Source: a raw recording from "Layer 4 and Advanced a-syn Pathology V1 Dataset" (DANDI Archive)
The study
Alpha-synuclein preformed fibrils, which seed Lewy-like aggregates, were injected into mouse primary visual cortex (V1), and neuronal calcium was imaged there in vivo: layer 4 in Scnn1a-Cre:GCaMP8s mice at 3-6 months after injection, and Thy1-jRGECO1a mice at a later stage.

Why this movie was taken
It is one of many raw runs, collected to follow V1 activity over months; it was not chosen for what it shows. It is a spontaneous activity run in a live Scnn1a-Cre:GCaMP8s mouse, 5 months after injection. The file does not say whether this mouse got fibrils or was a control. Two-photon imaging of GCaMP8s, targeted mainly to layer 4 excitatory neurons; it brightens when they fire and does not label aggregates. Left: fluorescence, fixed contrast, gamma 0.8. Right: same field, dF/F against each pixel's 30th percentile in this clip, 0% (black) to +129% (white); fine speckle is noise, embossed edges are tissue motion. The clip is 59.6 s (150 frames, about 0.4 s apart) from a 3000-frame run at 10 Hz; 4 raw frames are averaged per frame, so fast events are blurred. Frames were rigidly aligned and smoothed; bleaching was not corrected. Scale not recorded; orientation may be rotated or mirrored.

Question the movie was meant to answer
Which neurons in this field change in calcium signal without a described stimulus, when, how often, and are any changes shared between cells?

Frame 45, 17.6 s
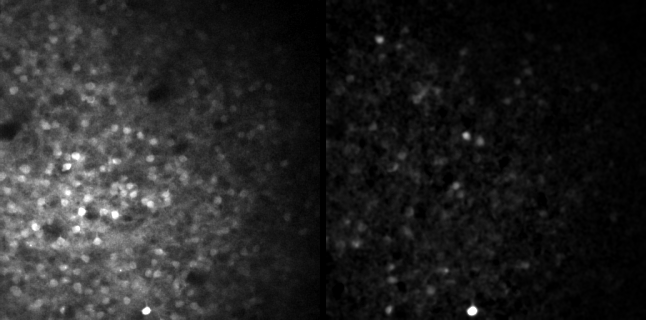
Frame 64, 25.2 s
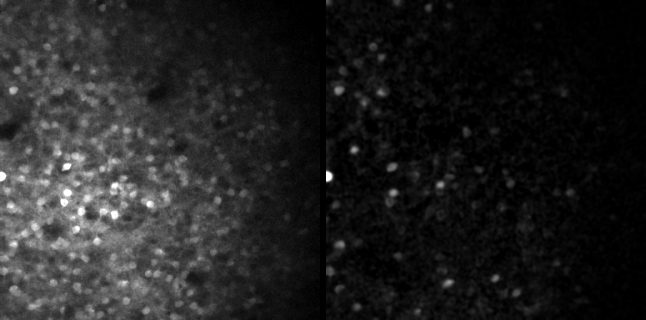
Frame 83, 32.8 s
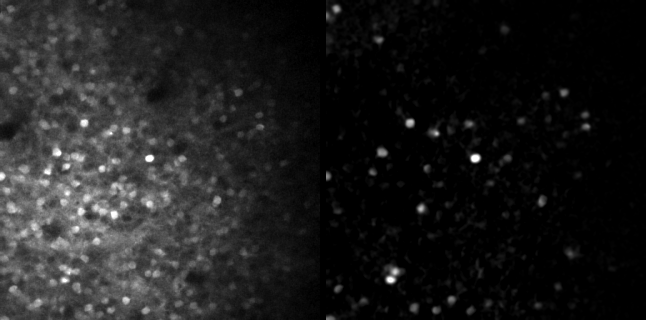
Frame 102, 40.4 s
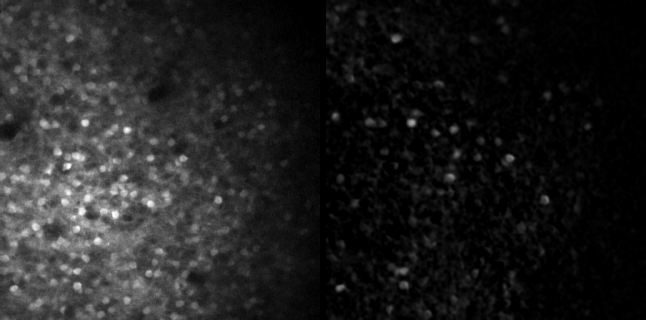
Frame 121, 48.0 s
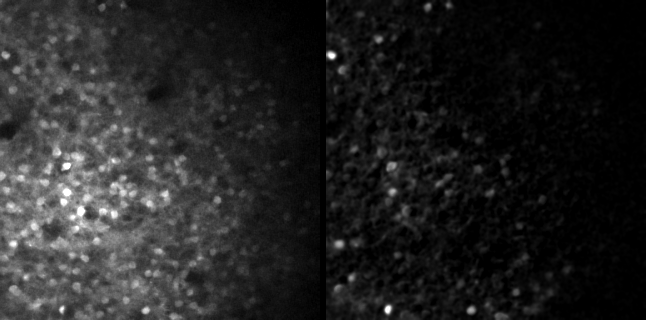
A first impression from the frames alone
A local group of at least six neurons active at about 20-28 s is active again at about 48-52 s. Seen in frames: in the close-ups the same positions are raised in both periods: the side soma and companion (20.4-22.0 s; 47.6-48.0 s), the ring-shaped soma (22.0-27.2 s; 48.0-50.8 s), both members of a touching pair (one strong at 20.4-25.2 s with the other faint at 25.2 s; both intense at 50.8 s), the clipped soma, and weakly the soma near the edge (20.4-25.2 s; 48.0-50.8 s). The notes report some of these bursts but do not link them as one group. A third member of the 22.4 s trio does not clearly return, although a soma close to its position does. Inference: this could be a local layer 4 ensemble sharing thalamic or recurrent input. Their onsets are staggered by seconds and the touching pair changes order, which is less like a single focus shift. Only two episodes exist and haze is present in both.

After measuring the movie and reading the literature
Scattered visual-cortex neurons, bright twice within one minute
In a one-minute recording from mouse visual cortex, 22 of 164 changing neurons were bright in two periods about 25 seconds apart, more than chance, but they are scattered rather than local, start in no shared order, and a slow shift in imaging depth could account for the match.

The test that matters most cannot be run: without a structural channel or z-stack, a slow change of imaging depth cannot be separated from firing. One proxy came out against firing alone. Fine structure far from any active cell tracks the population state (lag-corrected r=0.64, shuffle maximum 0.18). Removing one to three of its components leaves the match, but removing four reverses it, beyond every time-shifted control. Those components may carry weak activity, so this is not proof of drift.

What is seen is narrower than the first reader wrote. Seven named positions are brighter in both windows, four clearly and three weakly. The lower cell of the pair is not a member. The third trio soma, which the reader thought did not clearly return, does.

Across the field, 22 of 164 active somata are up in both windows against 12 expected. This is not created by the cells that drew the eye: without them it is 18 of 158 against 10. It also holds for unsaturated cells, stronger neuropil subtraction, and with the blurred end of window 2 removed.

The proposed local ensemble fails. The 22 cells are no closer together than random cells (p=0.65), the excess is at least as large outside the reader's quadrant, and onset order is unrelated between episodes. Nor is this pair of windows special: 91 of 1081 pairs overlap more, 45 are more similar, and regressing out global brightness, sharpness and shift removes search-wide significance (p=0.22). Similar long-range resemblance occurs in four of five other movies.

For activity: isolated somata brighten while 8 of 14 neighbours barely change, and three checked cell pairs occupy every on/off combination. Brightening outweighs dimming. I therefore put scattered spontaneous activity with partly recurring states at about 0.5, depth change as main cause at 0.35, chance 0.1 and a local ensemble 0.05. Running, arousal, thalamic input and fibril effects are untested; the record lacks behaviour and injection status.

Averaging and smoothing would not create recurrence. Single-plane imaging with only rigid alignment could, and a 60 s excerpt gives two episodes. The same cells could not be followed into other sessions.

No source paper was found. Recurring spontaneous ensembles in mouse V1 are known in layer 2/3 (PMC8376248); only the layer 4 setting is left as new, and two episodes do not establish it.

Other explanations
1. Slow depth drift or deformation as main cause (about 0.35).
FOR: far-structure covariation, reversal on removing four far components and on the earlier looser regression, 0.148 to -0.166 (its mask contains cell halos).
AGAINST: match survives removal of 1-3 components; far structure of the two windows is only weakly alike, 0.008 against -0.04 and -0.05 with other times; four outside frames with equal or greater far similarity had population similarity to window 1 of 0.025; no shared onset order.
The far components may themselves contain weak activity. Decisive test, a structural channel or z-stack, cannot be run here.

2. Chance or post hoc window choice (about 0.1).
AGAINST: overlap persists without the named cells, 18 of 158, p=0.0013.
FOR: 91 of 1081 window pairs overlap more; about 10 s elevations give few independent samples; circular shift also breaks shared drift.

3. Specific local layer 4 ensemble, the reader's idea (about 0.05).
AGAINST: no clustering (p=0.65), no order (rho=0.07), one named cell excluded, two others on at other times.

4. Neuropil haze alone: rejected. Overlap persists at coefficient 1.0, 17 of 153.

5. Fibril pathology: untestable, injection status absent.

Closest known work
Nearest, passages opened: PMC8376248. Same: co-active V1 groups in spontaneous activity, two-photon, circular-shift surrogates, some lasting across days. Differs: layer 2/3, GCaMP6, 5-minute sessions, healthy mice. Left as new: only layer 4 targeting and a fibril-study mouse, with two episodes.

PMC5030095 (passages opened). Same: layer 4 excitatory V1 imaging; such cells were largely unresponsive to locomotion in darkness, layer 4 like layer 2/3. Differs: no recurrence analysis in the passages read.

PMC8643497 (passages opened). Same: fibril-injected mice, awake cortex, raised spontaneous activity and synchrony. Differs: striatal injection, somatosensory layer 2/3, 9 months, with controls.

PMC7318612 (passages opened). Z-motion changes ROI intensity and apparent correlations; somata said to change little with displacements of a few microns.

PMC6971207 (not opened; opening seen): layer 4 V1 imaging of stimulus-driven plasticity.

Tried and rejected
- First depth regression: its mask contains cell halos (activity-only simulation on a similar mask r=0.51). Replaced by the far mask with time-shifted controls, which still came out against the match at four components.
- Change-map correlation between windows (0.54 all, 0.36 far) shares one reference and is inflated; replaced by independent references.
- Recurring sequence by eye: rejected, rho=0.07 over 23 cells.
- Matching to the 6-month movie: patch scores beat decoys at only about half of 11 test points, so rho=-0.04 for pair correlations is uninformative.
- Not run: all 3000 raw frames, visually evoked runs and a structural channel were not available.

